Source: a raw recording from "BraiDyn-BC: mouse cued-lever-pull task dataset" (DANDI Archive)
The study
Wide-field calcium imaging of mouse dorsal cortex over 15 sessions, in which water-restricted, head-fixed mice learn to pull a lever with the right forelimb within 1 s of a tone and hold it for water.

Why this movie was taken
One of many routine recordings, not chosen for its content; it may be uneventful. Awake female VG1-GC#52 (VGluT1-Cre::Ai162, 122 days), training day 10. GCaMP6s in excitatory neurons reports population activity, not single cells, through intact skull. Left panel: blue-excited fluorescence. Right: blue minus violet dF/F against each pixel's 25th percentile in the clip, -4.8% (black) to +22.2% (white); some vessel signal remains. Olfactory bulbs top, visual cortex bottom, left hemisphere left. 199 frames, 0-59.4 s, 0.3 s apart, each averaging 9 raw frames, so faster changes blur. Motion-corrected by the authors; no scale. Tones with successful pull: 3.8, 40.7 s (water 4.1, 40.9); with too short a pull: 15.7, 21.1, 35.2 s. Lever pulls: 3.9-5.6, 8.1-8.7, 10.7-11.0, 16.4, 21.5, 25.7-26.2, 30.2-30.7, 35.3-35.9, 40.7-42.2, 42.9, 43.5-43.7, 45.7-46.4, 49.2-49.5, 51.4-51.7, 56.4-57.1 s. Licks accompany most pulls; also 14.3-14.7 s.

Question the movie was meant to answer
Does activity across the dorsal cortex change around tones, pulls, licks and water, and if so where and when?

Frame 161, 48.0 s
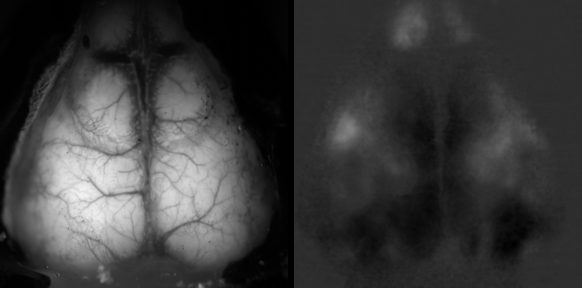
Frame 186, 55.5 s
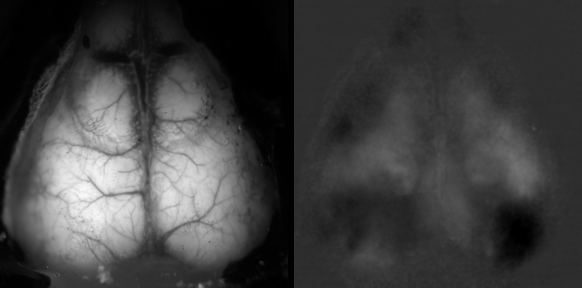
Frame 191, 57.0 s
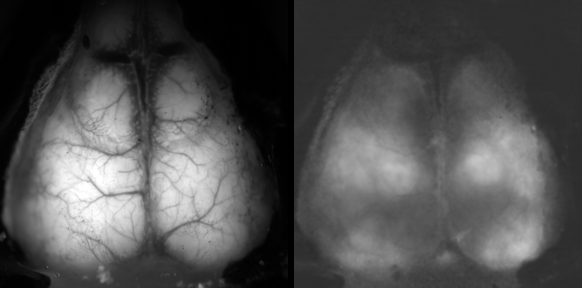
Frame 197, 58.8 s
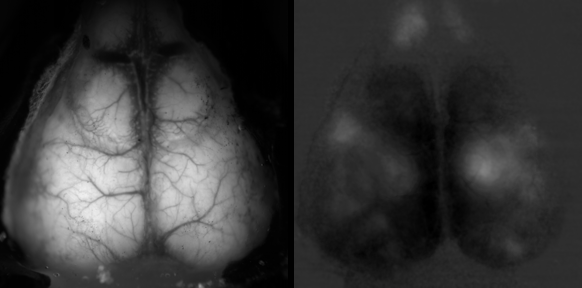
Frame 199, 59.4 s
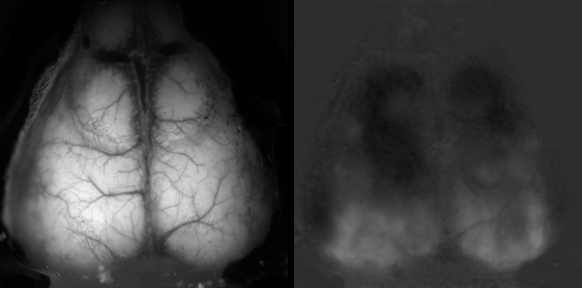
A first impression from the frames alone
A sharply bounded, one-sided bar of activity persists for seconds while the body is nearly still. In the frames, a bar much narrower than the usual limb/trunk patch appears within the left core at 50.7 s. It is sharpest at 52.5 s, still present at 54.3 s, fainter at 55.5-55.8 s, and perhaps visible as a streak within the next pull's response at 57.0 s. The right core shows only a diffuse patch at these times. The notes put the bar at about 5% above baseline until 55.5 s, with the load sensor near still from 54 s. GCaMP6s decay after a single volley should not last this long (established knowledge), so renewed activity is likely. Possible causes (inference) are tonic contact or muscle tone in one right body part, a held paw or hindlimb posture, a locally self-sustained assembly, or focal abnormal activity, which is a known concern in some lines with widespread cortical GCaMP6. A vessel or motion edge is less likely, because the bar fades gradually and does not follow a visible vessel.

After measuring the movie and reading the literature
A left-sided touch-cortex bar outlasts one lever pull
A small oblong spot in the left limb or trunk touch area of a mouse's cortex, which lit up after about half of the lever pulls in this clip, stayed active for about three seconds after one of the fifteen pulls, when most of the surrounding response was weak.

First, what could not be tested: body video, tactile mapping, an atlas overlay and 30 Hz violet traces were unavailable, so which body part drives this signal, and by what mechanism, stays inference.

The bar itself is real. At 52.5 s an oblong focus about 10 by 23 px wide at half height stands at +9.4% in the left limb/trunk somatosensory core, against +5.1% around it and +4.0% at the mirror site. None of 581 other positions matched its contrast in this window. It is nearly as strong in blue alone (4.0 points) as after correction (4.3), the implied violet contrast is -0.3, shifts are at most 0.04 px, and no vessel runs along it. Averaging nine raw frames blurs timing but cannot create a one-sided bar.

Two points in the first reader's account need correcting. The bar is not unique to this moment: the same footprint follows 8 of 15 pulls by amplitude, or 4 of 15 by a strict shape criterion, most clearly at 17.4 and 52.5 s. And it did not arise in a still animal: it came in two bouts after the 49.2 and 51.4 s pulls, and the load sensor dropped to 0.2 only at 54-56 s, as the bar was fading.

Persistence is a single event, 1 of 15 pulls. Its contrast took 2.1 s to halve, against 0.6-1.8 s after nine comparable pulls; five pulls that merged with others gave 0.9-6.0 s. The bar fell only from 9.4 to 5.2% in 3.6 s, but the surround also stayed at 3.4-4.8%, and the longest run above 2 points (2.7 s) is no longer than the 99th percentile of other positions. Continuing firing is likely, not shown.

My reading is ordinary somatotopy: input from one right-sided body part, probably hindlimb or trunk, keeps its sub-field active after a pull. Against it, none of 5 other movies shows the bar clearly, including the same mouse on days 1 and 15; the test finds a full-strength bar in 178-199 of 199 frames but could miss a weak one. One other mouse shows compact foci on both sides.

Epileptiform activity is unlikely: published events are brief, large and nearly always bilateral, 29 of 32 strong frames here lie within 3 s of a pull, and the authors report none.

The source paper describes limb areas slightly above baseline after reward, as area averages. Tonic S1 responses during a held forelimb posture are published. What is left is one clean mesoscale example in one mouse, modest until checked against video.

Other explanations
1. Passive tail of a strong focal volley without renewed firing: about 17%. For: contrast falls smoothly after 52.5 s, and 2.1 s is only just beyond the slowest comparable pull (1.8 s). Against: time constants in the same pixels after four other pulls were 0.39-1.2 s. Other fits in that call failed or covered interrupted decays.

2. Locally self-sustained assembly, or efference-driven activity without matching input: about 10%. Not excluded; untested.

3. Focal aberrant or epileptiform activity: about 3%. For: fixed, focal, seen in one mouse. Against: 29 of 32 strong frames fall within 3 s of a pull, it lasts seconds, and it is small beside the same area's pull response of up to 22%; published events are brief (<200 ms), large and nearly always bilateral. The authors report none. Brief spikes would be blurred by the 0.3 s averaging.

4. Vessel, haemodynamic, motion or display artefact: about 5%. For: a thin vessel crosses the bar; violet was only inferred. Against: blue 4.0 versus implied violet -0.3, shifts at most 0.04 px, no event clipping.

5. Fixed patch of stronger expression or clearer bone sharpening any limb response: about 7%. For: fixed shape. Against: strength relative to the bar region's own rise varies widely between pulls (contrast 4.3 at a 9.4% response, 1.6 at 13.9%), and dF/F normalises brightness.

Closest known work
Nearest opened: PMC10097678 (passages): mouse forelimb S1 under passive displacement; two-photon cells mostly phasic, occasionally tonic while the limb was held. Same: contralateral limb S1 activity that can persist during a held posture. Differs: forelimb, imposed movement, single cells. Left as new: one mesoscale example of a bar-shaped focus outlasting a self-made pull, with its cause untested.

PMC5604087 (opened in passages): aberrant events in GCaMP6 lines, brief, large, nearly always bilateral. Slc17a7 (VGluT1) results that I read were with Ai93 or Ai95, not Ai162. Same: wide-field transgenic GCaMP6. Differs: duration, laterality, amplitude, link to pulls.

PMC12307678 (source, opened in passages): area-averaged limb S1 slightly above baseline after reward; no sub-area focus.

PMC3400596 (abstract only): one contralateral focus for paw stimulation, rats, voltage dye. Differs: anaesthetised, evoked.

PMC6307530 (abstract only): vibration responses of mouse hindlimb S1 cells. Differs: imposed stimulus, cellular scale.

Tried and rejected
Motion, ceiling saturation, a vessel along the bar and creation by violet subtraction were tested and rejected. Floor clipping occurs only in 8 quiet frames.

Processing: 9-frame averaging blurs timing by 0.3 s and could turn repeated brief volleys into one smooth tail, but cannot make a one-sided bar. The 25th-percentile baseline comes from this clip, so absolute levels (+9.4%) depend on it; the rise and fall within the event do not. The one-minute excerpt limits the counts.

A coarse template scored many day-15 frames above 0.8 because it also picks up the broad patch; a finer one replaced it. My earlier comparison of the 2.1 s half-time used only two other pulls; a check extends it to all 15. The seed-correlation map is seeded on the bar and so is weak evidence.

Against the reading: the longest run above 2 points was 2.7 s, only equal to the 99th percentile over 581 positions (which include overlaps with the bar's neighbourhood), so run length alone is not outstanding.

